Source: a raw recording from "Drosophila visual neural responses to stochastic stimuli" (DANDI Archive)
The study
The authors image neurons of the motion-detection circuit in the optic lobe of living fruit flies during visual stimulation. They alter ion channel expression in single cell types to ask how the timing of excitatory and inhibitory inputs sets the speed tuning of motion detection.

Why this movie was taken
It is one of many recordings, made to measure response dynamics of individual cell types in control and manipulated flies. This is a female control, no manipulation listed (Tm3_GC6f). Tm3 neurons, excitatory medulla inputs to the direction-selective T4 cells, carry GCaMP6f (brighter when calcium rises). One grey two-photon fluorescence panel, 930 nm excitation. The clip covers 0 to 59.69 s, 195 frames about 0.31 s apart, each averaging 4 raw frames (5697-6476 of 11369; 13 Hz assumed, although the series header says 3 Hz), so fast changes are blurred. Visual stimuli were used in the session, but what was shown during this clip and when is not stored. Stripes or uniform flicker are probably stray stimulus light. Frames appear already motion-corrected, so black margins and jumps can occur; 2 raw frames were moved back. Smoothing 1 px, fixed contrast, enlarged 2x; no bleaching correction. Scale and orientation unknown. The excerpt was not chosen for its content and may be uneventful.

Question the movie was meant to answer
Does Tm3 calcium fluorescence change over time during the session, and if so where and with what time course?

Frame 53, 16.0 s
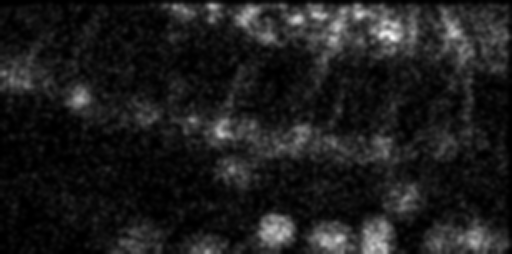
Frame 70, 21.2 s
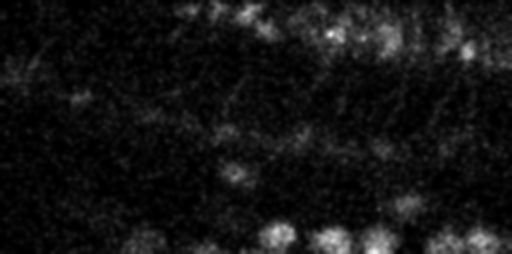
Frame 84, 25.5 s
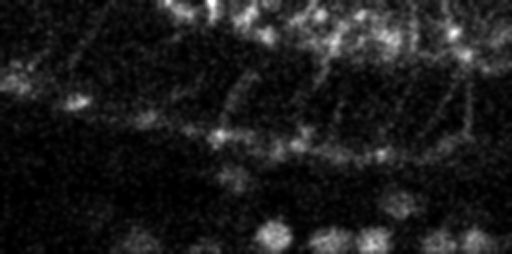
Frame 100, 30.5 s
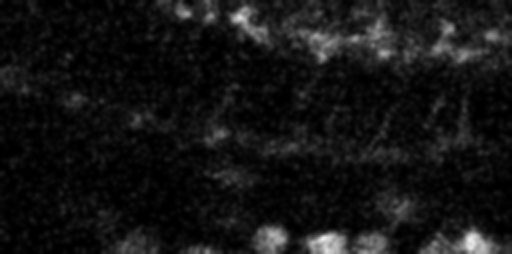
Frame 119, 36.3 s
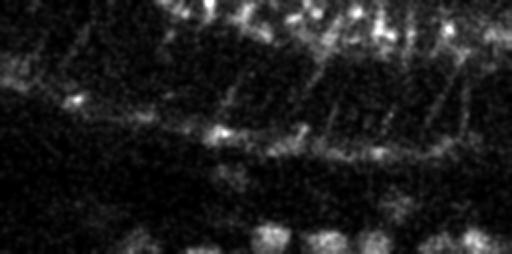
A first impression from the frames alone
A sublayer of the band probably moves opposite to the other Tm3 arbors in high phases. Seen: in several cycles the varicosities facing the neurites drop below their low-phase level while the middle layer and far side stay raised (about 15.1-15.7, 34.8-35.7, 38.5 and 47.1-47.7 s). In low phases this inner edge is the most visible part of the band (33.8, 40.6, 52.6 s). Known: Tm3 arborizes in several medulla layers and is driven by L1, and GABAergic inhibition shapes its response. Inference: one labelled cell type may have compartments of opposite polarity, from local inhibition on a high resting calcium, or a second labelled type with OFF-like or suppressed responses may lie in this sublayer. The notes report the same contrast in another control fly. A focal shift recurring with the stimulus is the main alternative.

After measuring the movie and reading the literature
A thin layer dims while other branches brighten
In two of three control flies, a thin row of swellings along one edge of a layer labelled as Tm3 neurons repeatedly drops below its resting brightness while the labelled branches on either side brighten; whether this is a second labelled cell type or Tm3 itself is untested.

The deciding tests of cause could not be run: there is no calcium-insensitive marker, no stimulus timing, no driver information and no single-cell labelling. What follows separates what is seen from what is guessed.

Seen. Most labelled processes behave as Tm3 should, brightening together for about five seconds and then fading. A thin row of varicosities on the band's neurite-facing edge does not. In the main fly 35% of its high-phase frames lie more than 2 SD below the resting level, against 2% at rest and none on the band's far side; dips occur in 5 of 5 cycles counted. A mask drawn from one cycle and tested on others fell to 0.55 and 0.74 in dip frames while neighbours rose 1.7-1.9 times. A depth profile places the effect in one narrow sheet with ordinary signal on both sides.

It is not a steady reversal in this fly. The edge recovers at the largest peaks and averages 1.04 over high phases, and its zero-lag correlation is weakly positive, turning negative only with a lead of about 0.6-0.9 s. 

A second control, rec_15982281, is cleaner: 63% of high-phase frames below rest, 7 of 7 cycles, mean 0.82. A third control shows none in 6 cycles, and three manipulated flies show none on a coarser test. So the finding holds for 2 of 3 controls, and planes may differ.

Averaging four frames blurs timing but cannot create a fall below rest; there is no projection, and the dip is the same without registration (0.56). A focus shift is unlikely because the neighbours stay raised in the same frames and in-plane shifts match between phases, but it is not excluded.

Inferred. One of eight cell bodies is also inverted, which would suit a second labelled cell type. Corrected for choosing the lowest of eight it is not significant (p=0.16), and it lies at the frame edge. I therefore give a second, tonically bright and stimulus-suppressed cell type about 50%, and opposite-signed Tm3 compartments about 30%. Such cells exist: Mi9 is active in the dark and silenced by light, and Tm9 calcium falls to ON bars. Naming this one would be a guess.

The source paper could not be opened and the record does not mention the sheet. The nearest study opened, PMC6845231, images Tm3 calcium in M1, M5 and M9/10 and describes no inverted layer in the passages read. What is left as new is the dipping sheet. If off-target, whole-band ROIs in this line may mix signs; if Tm3, it would be a new property. Single-cell labelling would decide.

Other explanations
1. Tm3 compartments of opposite polarity, by local inhibition on high resting calcium (about 30%). For: constant depth fits a Tm3 sub-arbor; Tm3 responses depend on GABA- and glutamate-gated channels. Against: published layer-resolved Tm3 calcium shows no inverted layer in passages read; absent in 1 of 3 controls, though a different plane could explain that.

2. An ordinary Tm3 sublayer with other stimulus or surround input (about 12%). For: stimulus unknown, and the edge leads by about 0.6 s with zero-lag correlation positive in the main movie. Against: the split is by depth within the same columns.

3. Focus change or movement locked to the stimulus (about 6%). For: single plane, no red marker; cannot be excluded. Against: the far side and middle layer are raised and seven of eight somata near or above low level in the same frames; in-plane shift matches between phases; rec_15982281 shows it most strongly with almost no in-plane shift.

4. Processing (under 2%). The movie is a single plane, not a projection. Averaging four raw frames blurs timing and mixes fast events, so the 0.6 s lead is coarse, but averaging cannot turn a rise into a fall below rest. The fixed contrast and gamma are monotonic. Registration is not needed (0.56 without it). The excerpt covers about 60 s, so persistence over the session is unknown.

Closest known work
PMC6845231 (opened, passages read): nearest. GCaMP6f in Tm3 by layer (M1, M5, M9/10) under full-field flashes. Same: Tm3 calcium by layer. Differs: control Tm3 calcium is described as opposite in sign to L1, with no antiphase sublayer. Under picrotoxin, dendritic Mi1 and Tm3 showed a small calcium decrease to light. Glutamate-sensor signal on Tm3 in M1 and M5 falls with light, but that is input. Left as new: a thin sheet in a Tm3-labelled band dipping below rest in 2 of 3 controls.

PMC8891015 (opened, passages read): Mi9 is tonically active in darkness and hyperpolarised by light; Tm3 is positive. Same: an antiphase cell in this circuit. Differs: voltage, separate cell type, not in a Tm3 line.

PMC8371135 (opened, passages read): Tm9 calcium decreases to ON bars. Differs: other cell type and pathway.

PMC5435463 (opened, passages read): T4 input anatomy only.
PMC13211874 (opened, no match for Tm3).
PMC6079023 (not opened, abstract only): Mi1 calcium falls when L1 is driven.

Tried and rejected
Went against the reading:
- Inner edge averages 1.04 over all main-movie high-phase frames, and 1.20 in the 24-30 s cycle.
- Zero-lag correlation is positive in the main movie.
- A mean-high below mean-low test finds only 47 and 108 of 6,503 pixels in the main movie, with held-out ratios 0.86 and 0.98.
- The inverted soma fails the eight-cell correction, p=0.16.
- Absent in control rec_15983280 and in 3 manipulated flies.

Other:
- A fixed-threshold phase split failed, replaced by percentiles.
- In-plane motion as cause: not supported.
- An unsupervised factor along the edge mixed in somata and was not used for numbers.

Could not be run: red-marker correction, volumetric focus check, stimulus alignment, single-cell labelling, receptor block.

